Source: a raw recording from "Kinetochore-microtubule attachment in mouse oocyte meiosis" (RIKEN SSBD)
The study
The authors ask how the stability of attachments between kinetochores and spindle microtubules is regulated in space and time during meiosis I in mouse oocytes, considering Aurora B/C kinases, Cdk1 and the phosphatase PP2A.

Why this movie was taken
It is one of several recordings in the collection of live oocytes expressing a PP2A regulatory subunit fused to three mEGFPs; others carry a B56 subunit. Here the fusion is PR72 according to the record (B2alpha in the file name). No drug or other treatment is stated. Left panel: fluorescence, green for the PR72 fusion, magenta for H2B-mCherry (chromosomes), a maximum projection of 17 confocal planes 1.5 µm apart, so depth is lost. Right panel: transmitted light, middle plane only. Each field is 30 µm wide (0.068 µm per pixel in the raw data). There are 60 frames, about 15 min apart, from 0 to 887 min; the stage at time 0 is not recorded. Whole-field jumps are probably microscope re-centring. Images are smoothed, gamma 0.8, with fixed contrast per channel, so weak signal may be mostly background; bleaching is uncorrected.

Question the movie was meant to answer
Where is the PR72 fusion relative to the chromosomes and the rest of the cell, and does this change over the recording?

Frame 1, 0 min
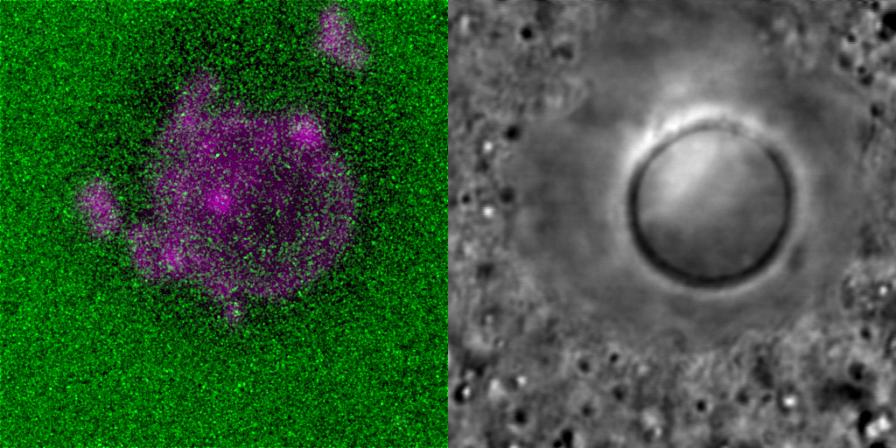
This is a fully grown mouse oocyte still in prophase I arrest, with its large nucleus, the germinal vesicle, intact. In transmitted light the smooth nucleoplasm excludes the granular, organelle-filled cytoplasm and holds one round nucleolus about 11 µm across. H2B-mCherry shows chromatin wrapped around that nucleolus, with brighter clumps that are probably chromocentres of clustered pericentromeric heterochromatin, plus a few separate masses elsewhere in the nucleus. Such a perinucleolar shell is known from oocytes that have stopped transcribing and are competent to mature.

In other work, high cAMP keeps Cdk1 low during arrest. When Cdk1 activates, the envelope breaks down, chromosomes condense, and a spindle forms and captures kinetochores. Aurora B/C phosphorylation destabilises those attachments and PP2A opposes it. PP2A is a scaffold and a catalytic subunit joined to an interchangeable regulatory subunit that directs where it acts; B56 forms bring it to kinetochores. The recording asks whether PR72 does something similar.

For now the PR72 fusion fills the cytoplasm diffusely and is weaker over the nucleus, so it appears largely kept out by the envelope. It shows no enrichment on chromatin; the residual speckle there may be noise or cytoplasm projected from above and below.

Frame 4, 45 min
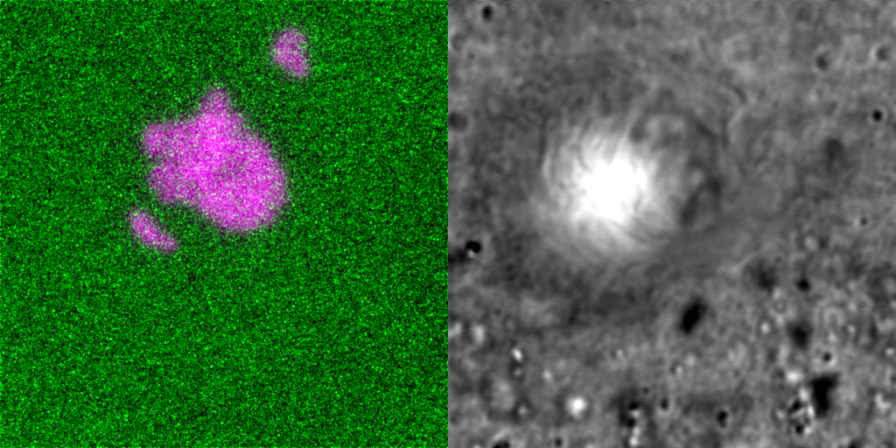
The oocyte has left prophase arrest and broken down its germinal vesicle, which implies that Cdk1 has been activated. At 15 min the nucleus and nucleolus were still intact. By 30 min the nucleolus had faded and shrunk, and by 45 min only dark remnants are left and granular cytoplasm has moved into the former nuclear space. The perinucleolar chromatin has meanwhile collapsed into a compact, brighter H2B mass about 10 µm across, as expected of condensation, with two outlying pieces still separate.

A bright body lies beside and partly over the chromosomes. It was already there at 15 min, with the nucleus intact, so it is unlikely to be a microtubule array that grew after breakdown. Other oocytes of this collection carry similar bright or sharp-edged round bodies, in one case outside the still intact nucleus, so it is probably a refractile inclusion such as an oil or lipid droplet, seen out of focus; the streaks in it could be material viewed through it.

The PR72 fusion was still much weaker around the chromatin at 30 min, under half its cytoplasmic level, but is nearly even across the field at 45 min, so the envelope barrier was lost in that interval and the fusion can now reach the chromosomes. Access has not brought enrichment: no kinetochore-like spots stand out.

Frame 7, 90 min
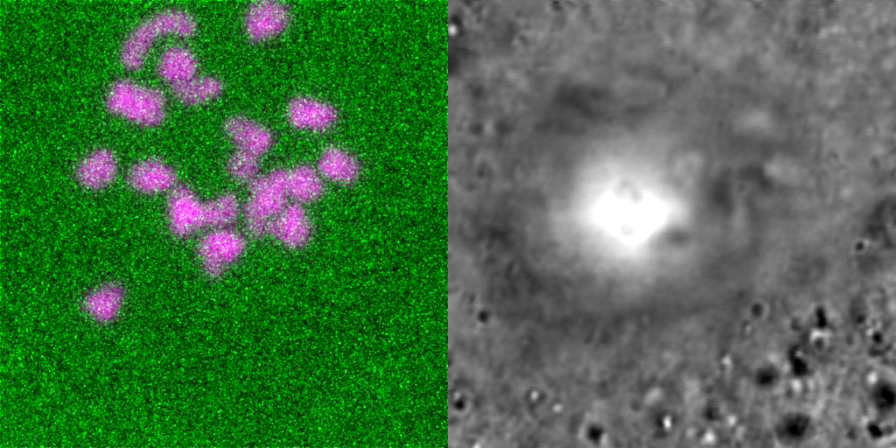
The oocyte has resolved its condensed chromatin mass into separate chromosomes, entering early prometaphase I. The mass was still compact at 60 min, had opened into a curved, lobed arc by 75 min, and by 90 min is about 18–20 H2B-labelled bodies spread over about 25 µm, outliers included. Mouse oocytes have 20 bivalents, so most bodies are probably single bivalents, with some touching or overlapping in projection. The two outlying pieces have stayed apart and now look bivalent-sized.

In other work on mouse oocytes, a growing ball of microtubules pushes chromosomes outward onto its surface as they individualise. The outward spread fits that, and the broad zone largely free of large granules could be the space the microtubules fill, but tubulin is unlabelled. The bright body among the bivalents is no evidence for it, being probably a refractile inclusion. No spindle poles or chromosome alignment are evident, so stable bipolar attachment is probably still far off.

The PR72 fusion remains diffuse. Individual bivalents now give a better test, yet none shows paired kinetochore-like spots or a clear rim, though weak enrichment could be lost in the noise.

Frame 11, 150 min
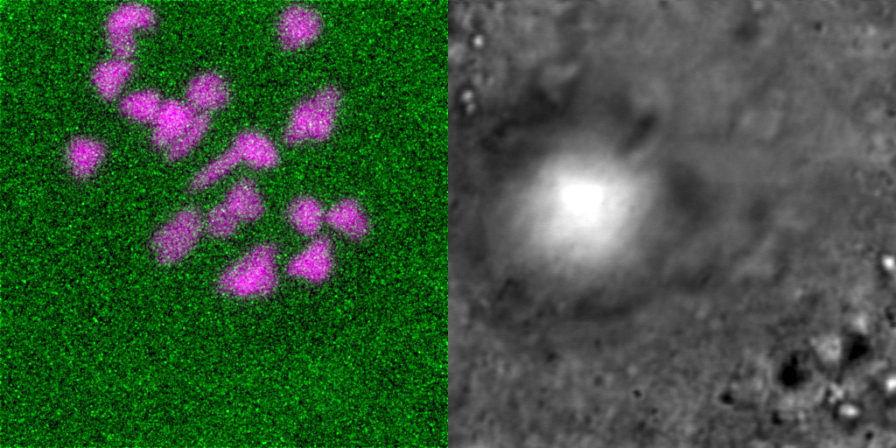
The oocyte remains in prometaphase I, with its bivalents still moving and now perhaps coming under directed pull. They separated further through 105 and 120 min, so individualisation continued, but the whole group stayed about 25 µm across, partly cut by the field's edge. From about 120 min more bodies look drawn out, and by 150 min several share a diagonal tilt across a loose band of chromosomes, with outliers on either side. This could be early microtubule tension along a nascent spindle axis, though bivalents lying obliquely or overlapping in projection could look similar. There is no tight metaphase plate, so many attachments are probably still being made and corrected.

The bivalents lie around a zone largely free of granules, which fits an early microtubule mass with chromosomes on its surface, but no clear bipolar spindle is visible. The bright, probably refractile inclusion still overlies part of the group.

The PR72 fusion stays diffuse, without kinetochore-like spots even on stretched bivalents. Its overall level rises and falls by 10–20% from frame to frame, so the low value at 150 min is not by itself evidence of bleaching.

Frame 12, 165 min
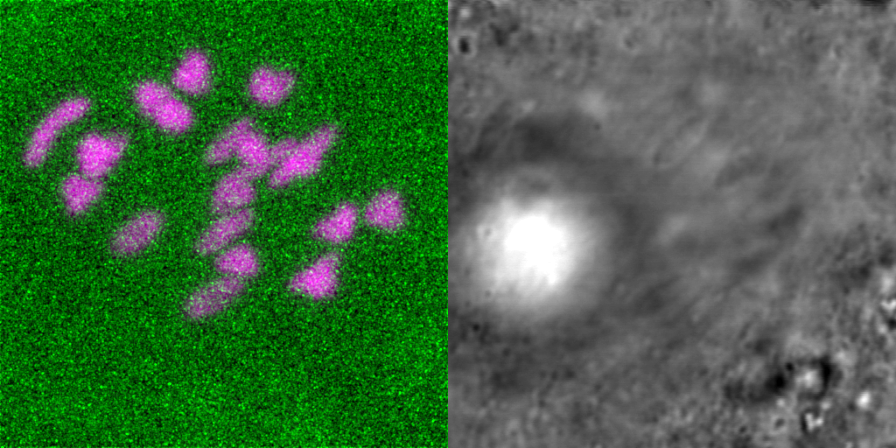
The oocyte is still in prometaphase I, but its bivalents are becoming more ordered. About six now form a loose row through the middle of the group, and several share a diagonal tilt across it, as expected if sister kinetochore pairs are being pulled toward opposite poles. Others still lie on both sides, including a curved bivalent stretched to about 6 µm, and the group still spans about 25 µm. This is probably early congression with attachments still unequal or being corrected, although projection could exaggerate the row.

Faint streaks parallel to that tilt now run through the granule-poor zone among the chromosomes, perhaps early spindle fibres, though some may be bivalents themselves. The bright inclusion has moved several micrometres to the edge of the group while the bivalents keep their order, so it is not what holds them.

The PR72 fusion stays diffuse, with no spots even at the ends of stretched bivalents.

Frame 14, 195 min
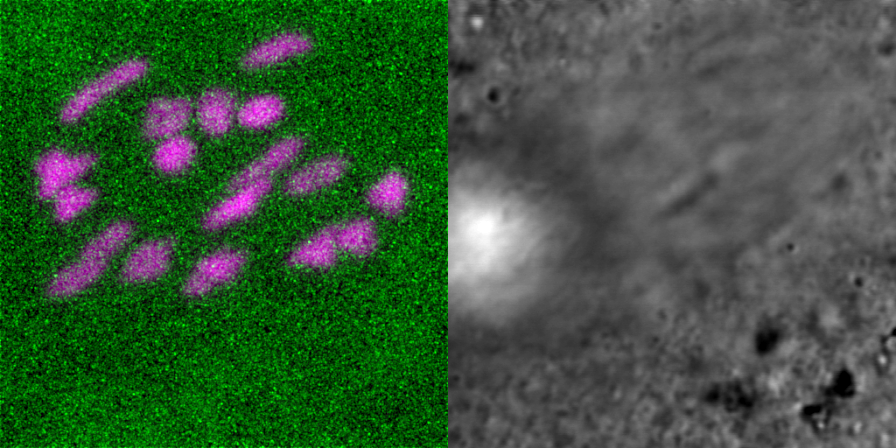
The oocyte is still in prometaphase I, but its spindle now seems to be pulling bivalents along a common axis. The long bivalent at the group's edge was curved at 165 and 180 min, and by 195 min is straight and about 7 µm long. Others now share its tilt, as expected if homologous kinetochores are drawn toward opposite poles. Several bodies remain compact, so orientation or tension is probably uneven, though end-on views look similar.

The loose row had opened by 180 min and is gone at 195 min, so my reading of it as early congression was premature. The granule-poor zone contains faint streaks along the same axis, probably spindle fibres, although the darkest matches a central bivalent. The bright inclusion has slid partly out of view to the side, away from the chromosomes.

The PR72 fusion shows no enrichment at stretched ends, so tension, if present, has not brought visible recruitment. Its signal is about 15% lower around the chromosomes than 8 µm away, a first weak hint that the spindle region holds less of it.

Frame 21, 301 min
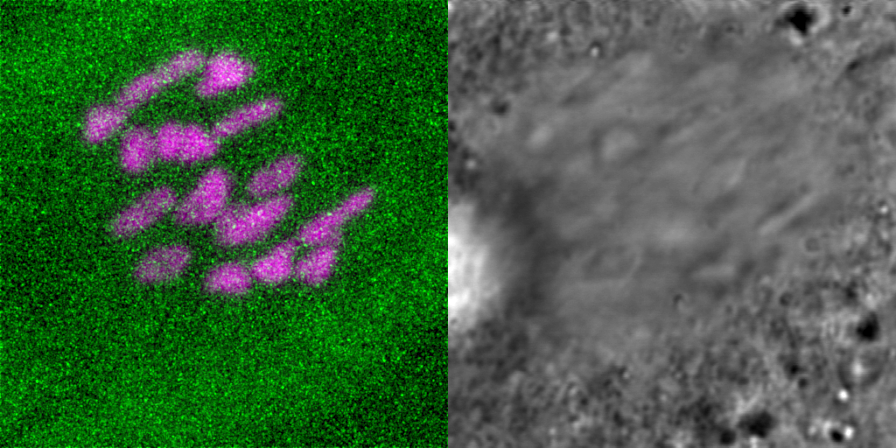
The oocyte is in prometaphase I and is now congressing its bivalents on what is probably a bipolar spindle. Along their shared tilt, the bivalents' spread shrank from about 25 µm at 195 min to about 17–18 µm by 241 min, leaving a broad band across that axis. It has hardly tightened since. At 301 min several stretched bivalents still lie off-centre, so attachments are probably still being exchanged or balanced, although projection thickens the band. The granule-poor zone now has parallel streaks and granular cytoplasm on both flanks, as expected of a spindle excluding organelles.

The bright inclusion stays to one side of the chromosomes and is sliding out of the field. It lies roughly along the tilt axis, but nothing marks it as a pole.

The PR72 fusion shows no spots at stretched bivalent ends. It is about 15% weaker at the chromosomes than in cytoplasm 3–5 µm away, and tends to be weaker where granules are sparse, which fits mild exclusion from the spindle, though uneven illumination could contribute.

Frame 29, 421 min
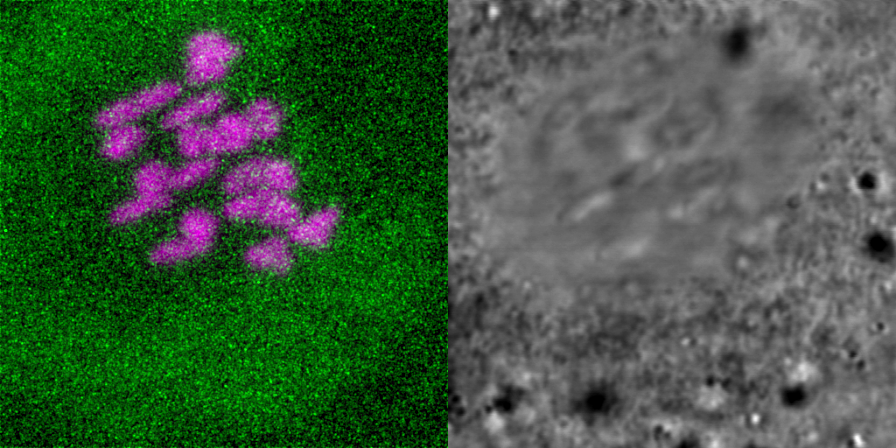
The oocyte is still working toward alignment in late prometaphase I, about 6 h after germinal vesicle breakdown: its spindle persists, but no tight metaphase plate has formed. Bivalents remain in a broad band across the shared axis, now roughly 14 µm deep along it against about 17 µm at 301 min, a modest and uneven narrowing. Neighbours keep rearranging between frames, as expected of oscillation and attachment exchange, though projection adds to the overlaps. No separated sets of homologues are visible, so anaphase I has not begun.

The presumed spindle is now clearer in transmitted light: an oval, granule-poor zone about 20 µm long, bordered by organelle-rich cytoplasm. The bright inclusion left across the field's margin by about 391 min without any change in the spindle, so it was not part of a pole.

The PR72 fusion still forms no spots at bivalent ends. It is now about 20% weaker at the chromosomes than in cytoplasm 4–6 µm away, and the dim area largely follows the oval spindle zone, which strengthens the case for partial exclusion. A second dim area on one flank lies outside the spindle and needs another cause, perhaps thinner cytoplasm or an overlying inclusion.

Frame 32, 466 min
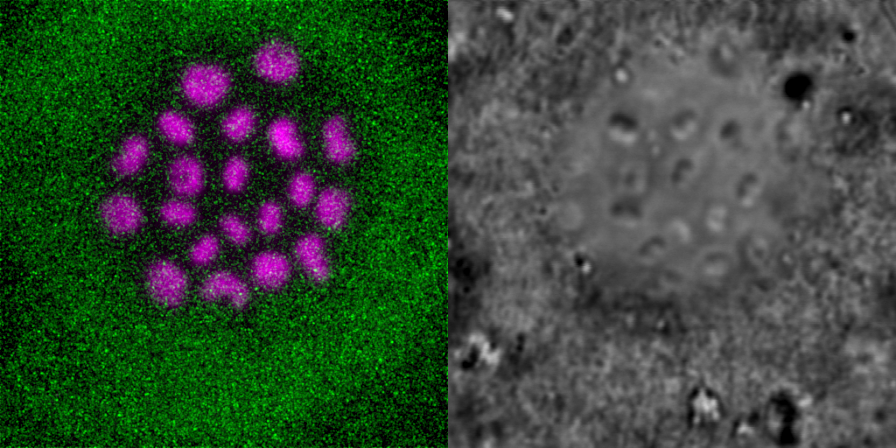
The oocyte's spindle has probably rotated so that we now look along its axis at a nearly face-on chromosome plate. The elongated bivalents of 421 min shorten in outline by 451 min, and at 466 min become compact profiles in a disc about 17–20 µm across. The granule-poor zone rounds up in step. Real dispersal is less likely, since most bivalents appear together in the single transmitted-light plane, implying similar depth. Exactly 20 separate bodies are countable, matching the bivalent number; smaller profiles tend to lie inside and larger ones outside. Part of the earlier band depth may therefore have been oblique viewing, so alignment may have been better than I judged, though plate thickness is now hidden. Nothing indicates anaphase.

The PR72 fusion is now clearly dimmer across the round spindle zone, with under half the signal of the cytoplasm 3–5 µm outside it: end-on, less overlying cytoplasm enters the projection. In two oocytes of the same collection carrying the B56 fusion, signal over the metaphase chromosomes is as high as or higher than around them, so projection of a spindle does not by itself produce this hole. PR72 is probably partly excluded. It still shows no spots or rims on bivalents.

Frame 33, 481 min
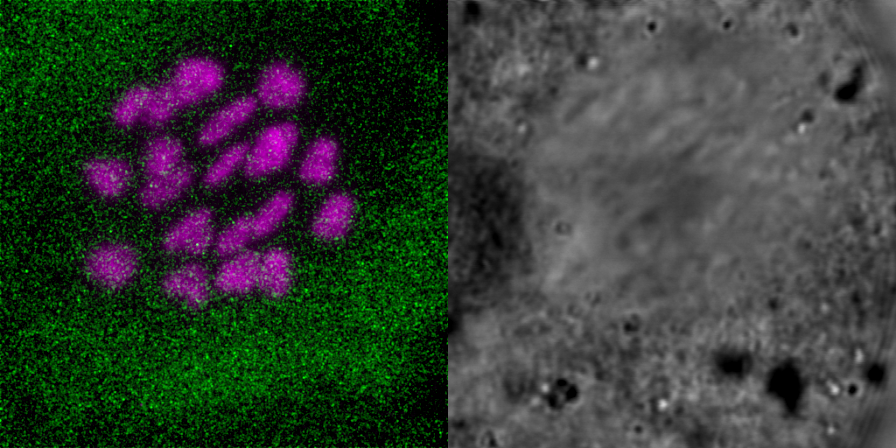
The oocyte's spindle has tilted back out of its end-on orientation, so its axis again lies partly across the view. Round profiles at 466 min are now bars, some about 5 µm long, sharing one diagonal, and fine streaks in the granule-poor zone run the same way, probably spindle fibres. This supports the rotation I inferred last time. About 19 bodies are still distinguishable, some touching, and no homologue sets have separated, so this is not anaphase.

The cell edge has also come into view beside the spindle, with chromosomes only several micrometres from it. In other work, actin carries the meiosis I spindle to the cortex for polar body extrusion. This could be that migration, but rolling of the whole oocyte could bring both the edge and the tilt into view.

PR72 remains depleted over the spindle, but its dimness toward the edge may partly reflect thinner cytoplasm. Stretched bivalents still show no consistent spots at their ends.

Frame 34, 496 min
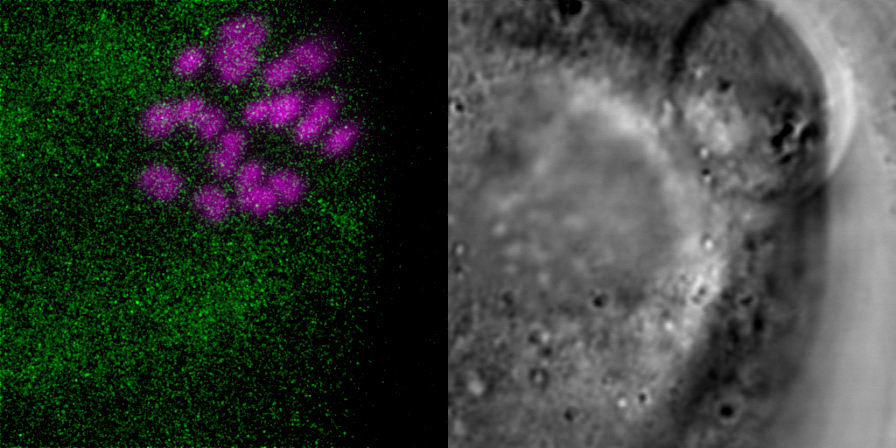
The oocyte has probably just entered anaphase I, and we see one set of homologues at or near its surface. About 18 H2B-labelled bodies remain, but they are smaller than the bivalents of 481 min, are spread over about 15 rather than 20 µm, and together carry only about 60% of the earlier H2B signal at nearly the same brightness per area. That is what one separated set looks like in an oocyte of the same collection caught 15 min after its homologues parted. The partner set is not in view, and loss of some chromosomes from the imaged depth could also lower the total, so this is not proof.

The chromosomes lie partly over a rounded bulge more than 10 µm across. It could be the first polar body beginning to form, about 7.5 h after germinal vesicle breakdown. However, the whole cell has shifted in the field, so another part of the surface may have rolled into view. The chromosomes no longer match the granule-poor zone in the single transmitted-light plane, so they probably lie at another depth.

The PR72 fusion stays diffuse, without spots or rims on chromosomes. Its fall toward the bulge probably reflects thinner cytoplasm at least in part, making spindle exclusion hard to judge here.

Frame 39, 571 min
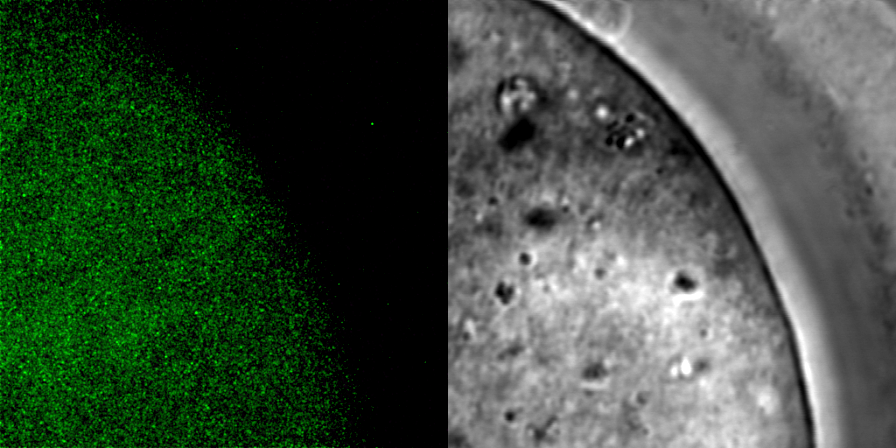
The oocyte has very probably carried out anaphase I, although only one product was seen and its outcome is now hidden. Within 15 min of 496 min, the separate H2B-labelled bodies became one bright mass about 10 by 7 µm, inside a broad rounded lobe with a dark cleft nearby. In other work, APC/C activation releases separase to cut arm cohesin, and separated homologues gather compactly at each pole. Two other oocytes of this collection pack their chromosomes this way right after their homologues part, whereas no such packing occurred here in hours of prometaphase. The mass covers about a third of the area the chromosomes did at 481 min and carries about a third of their H2B signal, so it is probably one set, though overlap in projection lowers both figures. The cleft is probably a cytokinetic furrow, though a tilted cell edge could look similar.

By 526 min only a sliver of chromatin remains at the field's margin, then none. The oocyte has evidently moved relative to the field, so the smooth cortex beneath the zona at 571 min neither confirms nor excludes a polar body elsewhere.

The PR72 fusion showed no clear enrichment on the compact mass. It now fills the cytoplasm without a cortical rim; its brightening since 541 min probably reflects thicker cytoplasm in view.

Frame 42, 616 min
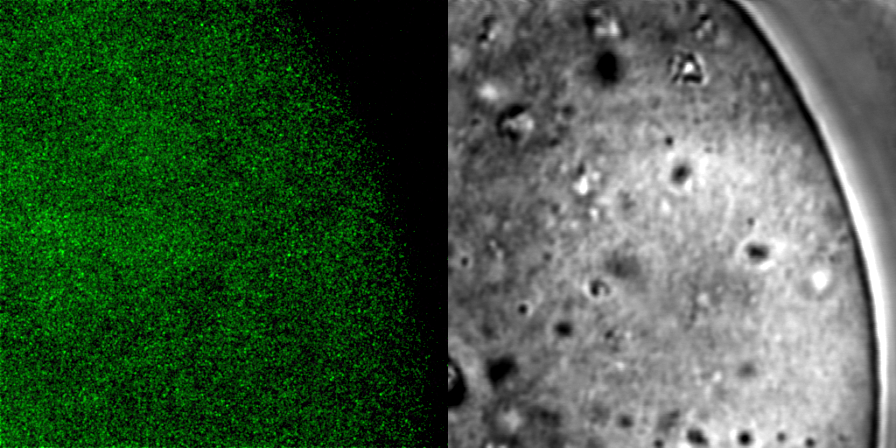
The oocyte shows no new meiotic event here, because its chromosomes remain out of view. No H2B signal appears between 571 and 616 min, so neither the outcome of the probable anaphase I nor any passage into meiosis II can be judged. The visible surface stays a smooth arc beneath the zona, with no furrow or polar body on this stretch. More cytoplasm has entered the field, through oocyte movement or re-centring rather than growth.

The large inclusions differ so much between frames that few can be followed. Cytoplasmic mixing could carry them through the focal plane, and actin- and motor-driven organelle movement is known in mouse oocytes, but slight rolling of the cell would look similar.

The PR72 fusion remains diffuse, with no cortical rim or enrichment on inclusions. Its gradual fall toward the edge fits thinning cytoplasm. This shows a persistent soluble-looking pool, but says nothing new about chromosomes.

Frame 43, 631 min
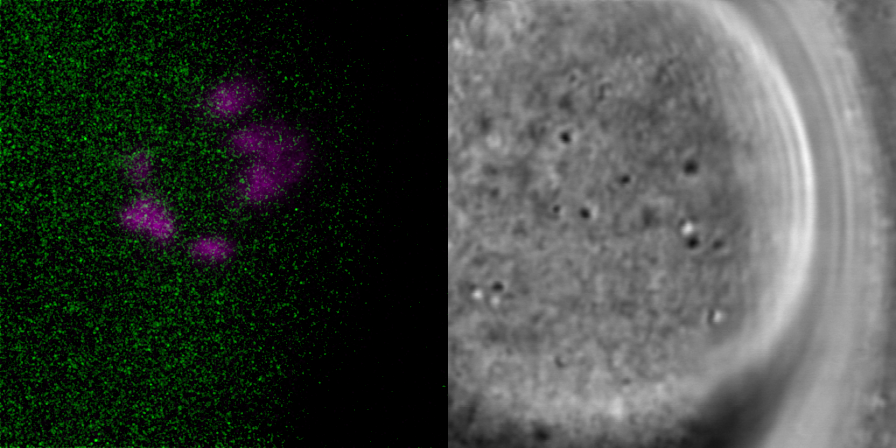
The oocyte's chromosomes are back in view, no longer packed into the single mass seen at about 511 min. H2B-mCherry now marks about five blurred bodies in an open ring roughly 12 µm across, the largest a crescent about 5 µm long. Together they carry less than half the signal of that mass, so much of the set probably lies outside the imaged depth. The set has probably loosened since anaphase I, as separated sets do within about two hours in other oocytes of this collection. It could be the egg's chromosomes being rearranged on a forming meiosis II spindle, or a set dispersing in a polar body. Each body may contain several chromosomes, but blur and projection prevent a count.

Chromatin again lies at a broad, finely granular lobe with a cleft beside it, as at 511 min. This favours a division product, though a bulging cortex is still possible. The abrupt change of whole view indicates cell movement or re-centring, so these changes need not have occurred within 15 min. No second chromosome set is visible, leaving the partner set unlocated.

The PR72 fusion remains diffuse, without spots or rims on the chromatin, and falls toward the cell edge.

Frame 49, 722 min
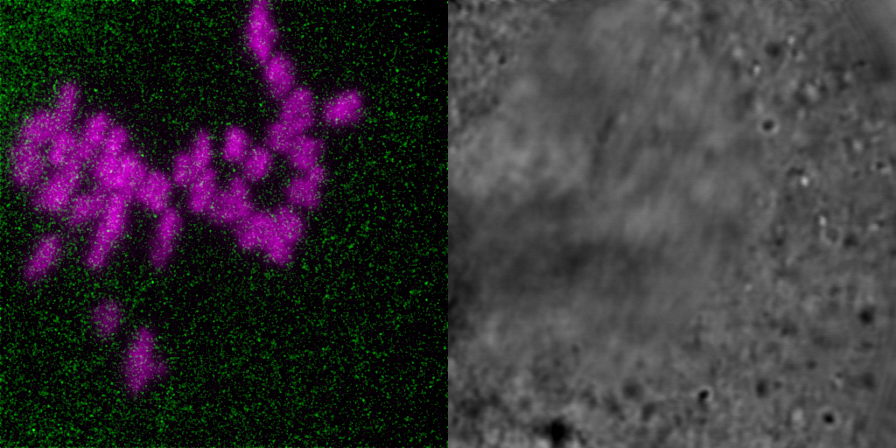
The oocyte now shows both products of anaphase I lying together: at 722 min about 40 small H2B-labelled bodies form two joined groups, twice the bivalent number. From 646 to 692 min about 20 bodies, one set of dyads, lay scattered through a rounded lobe about 28 µm across that nearly filled the field, with a cleft at its base. That lobe resembles the large first polar bodies of other oocytes in this collection. At 707 min about 18 bodies, some up to 5 µm long and sharing a tilt, were in view, and further chromatin was just visible at the field's inner edge. At 722 min a second group lies on that inner side and touches the first, and the H2B signal has nearly doubled.

The bodies are smaller than the earlier bivalents, so homologues have separated. Division into two cells has probably failed or reversed, bringing both sets back into one cytoplasm; the furrow's regression itself was not seen. Two neighbouring cells overlapping in projection could look similar here, but faint parallel streaks run through the zone, suggesting a common spindle is forming. An irregular band with outliers remains, far from a plate.

The PR72 fusion is weak around the chromosomes, which may reflect depth as well as exclusion. Pale flecks overlie chromatin without kinetochore-like pairs; noise or bleed-through from brighter H2B could explain them.

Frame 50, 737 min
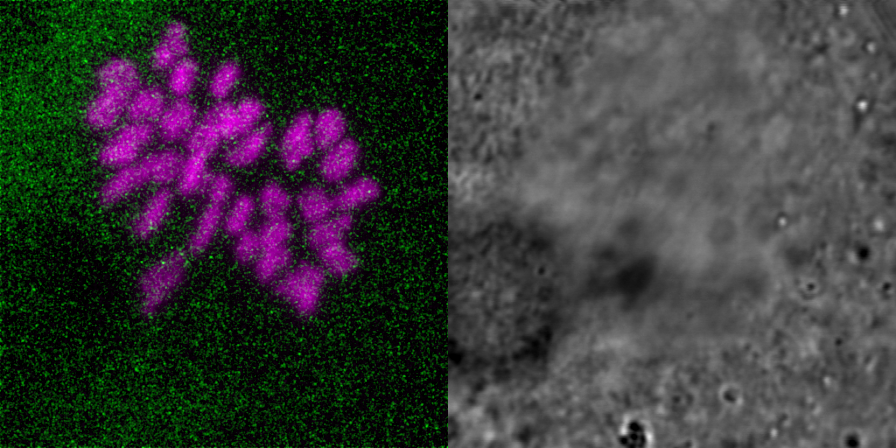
The oocyte is gathering both chromosome sets on what is probably a single spindle. The outliers of 722 min have come in, and the whole set now lies within about 22 µm, down from about 28 µm, though rotation could shorten this. Many bodies share one tilt, and the granule-poor zone has faint streaks close to it, as expected of microtubule tension.

More than 30 H2B-labelled bodies can be distinguished, clearly more than the 20 seen at 466 min, and their total H2B signal is at least that of the full chromosome complement before anaphase. That fits about 40 dyads, the products of anaphase I, kept in one cell after cytokinesis failed. Sister separation within a single set could also give about 40 bodies, but would not account for so much H2B. The two groups are no longer distinct, so the sets are mixing. A dark, granular, rounded body about 10 µm across lies beside the spindle, probably an inclusion.

The PR72 fusion is brighter in one flanking area of granular cytoplasm and about 20% lower over the chromosomes than just around them. It is lowest over the dark inclusion and also dim toward the cell edge, so only part of the dimness can be put down to the spindle. Flecks cover chromatin evenly, without kinetochore-like pairs, which fits noise or bleed-through.

